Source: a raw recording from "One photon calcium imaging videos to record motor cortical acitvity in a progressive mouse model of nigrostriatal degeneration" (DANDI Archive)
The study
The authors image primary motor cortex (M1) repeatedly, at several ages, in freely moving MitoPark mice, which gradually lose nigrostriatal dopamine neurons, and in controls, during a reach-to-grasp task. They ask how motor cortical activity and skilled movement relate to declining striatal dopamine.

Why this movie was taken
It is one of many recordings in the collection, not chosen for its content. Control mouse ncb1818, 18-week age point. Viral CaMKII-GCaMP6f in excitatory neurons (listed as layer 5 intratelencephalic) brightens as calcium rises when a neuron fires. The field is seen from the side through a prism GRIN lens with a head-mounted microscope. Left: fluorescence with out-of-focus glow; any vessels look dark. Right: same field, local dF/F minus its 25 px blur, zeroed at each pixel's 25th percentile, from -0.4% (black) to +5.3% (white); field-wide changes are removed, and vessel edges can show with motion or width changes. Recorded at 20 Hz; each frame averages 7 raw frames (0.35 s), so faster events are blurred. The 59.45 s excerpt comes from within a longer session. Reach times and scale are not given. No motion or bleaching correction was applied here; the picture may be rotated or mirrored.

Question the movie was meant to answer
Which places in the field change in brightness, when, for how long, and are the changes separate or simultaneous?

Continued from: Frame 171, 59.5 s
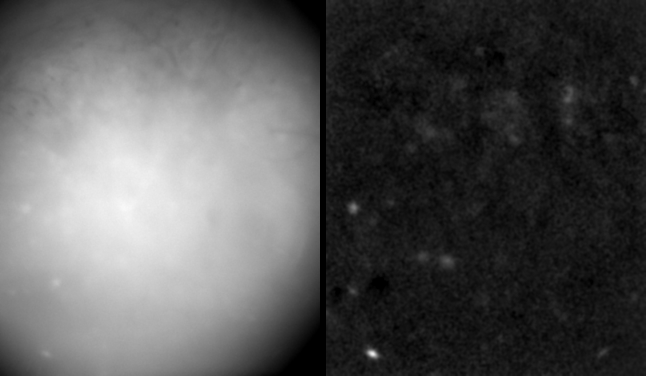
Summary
Motor cortex excitatory neurons admit calcium when they fire, and GCaMP6f reports it, fading as calcium is cleared. Brief signals suggest bursts, and signals lasting many seconds suggest repeated firing. Activity here was sparse and kept moving between small groups. Scattered cells were active at 0 s, and two mid-field neurons switched on in sequence at 5.6 to 7.0 s. A far-end group built from about 12 s, peaked near 15 s and waned by about 19 s. Its two main compact cells then fired again in turn, near 20.5 and 23 s. The population was sparsest around 28 to 29 s and again near 49 s. Between these, a far-edge group and a mid-field neuron were recruited at 29.4 to 31.5 s. The mid-field neuron tapered, strengthened again to a peak near 41 s, then declined until about 51 s. Short, staggered episodes filled the rest. One neuron near the near-end edge behaved differently: it was dim at 0 s, rose over about 5 s to a peak near 8 to 10 s, then declined slowly and smoothly for the rest of the excerpt, halving by about 24 to 27 s. Its raw contrast at the end was still more than twice that at 0 s.

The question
The movie answers this partly. It clearly shows compact, probably single-cell changes at many separate places. Most sources stayed above half their peak for about two seconds (median of 75 sites), whereas the dominant neuron did so for about twenty. Most changes are staggered. Some start together, such as three far-end cells and the mid-field neuron around 39.5 to 40.2 s, but their time courses then diverge. Diffuse patches cannot be assigned to cells, and vessel streaks (19.9, 33.2 and 54.2 to 55.3 s) make some changes doubtful, although measured shifts stayed within about 0.6 px. The right panel saturates on the brightest cells, and its reference level reflects each site's own history, so below reference does not mean silent. Local background subtraction removes any field-wide change, so population-wide synchrony cannot be judged, and 0.35 s averaging hides fast order.

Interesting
1. The dominant neuron rises within seconds but fades over tens of seconds. This could be a slow, state-dependent firing mode, or a cell with strong indicator expression and abnormal calcium handling; ultralong calcium events have been seen in cultured neurons after prolonged GCaMP expression (PMC9699699). I am confident of the signal change, but not its cause. A second source probably overlaps it during the first few seconds, but afterward the glow keeps its width and position. Whole-session traces and cell-targeted electrical recording would test this.

2. Cells that start together often stop separately (5.2 to 7.3, 29.4 to 31.5 and 39.5 to 46.5 s), and the two far-end cells that rose together near 12 s fired about 2.5 s apart the next time. Shared input may start firing while each cell's own inputs or excitability set its course. I am moderately sure of the pattern, but chance remains possible. Comparing onset and offset correlations with time-shuffled traces, aligned to behaviour, would test it.

3. Many sites are reused: a near-end source is bright at 0 and 59.5 s, a cell beside the dominant neuron bursts near 24, 38 and 43 s, and a mid-field pair brightens together at 43.4 and 59.5 s. They may be neurons repeatedly recruited by similar inputs or movements. Reuse is fairly certain, its meaning is not. Registered cells could be followed across many reaches.

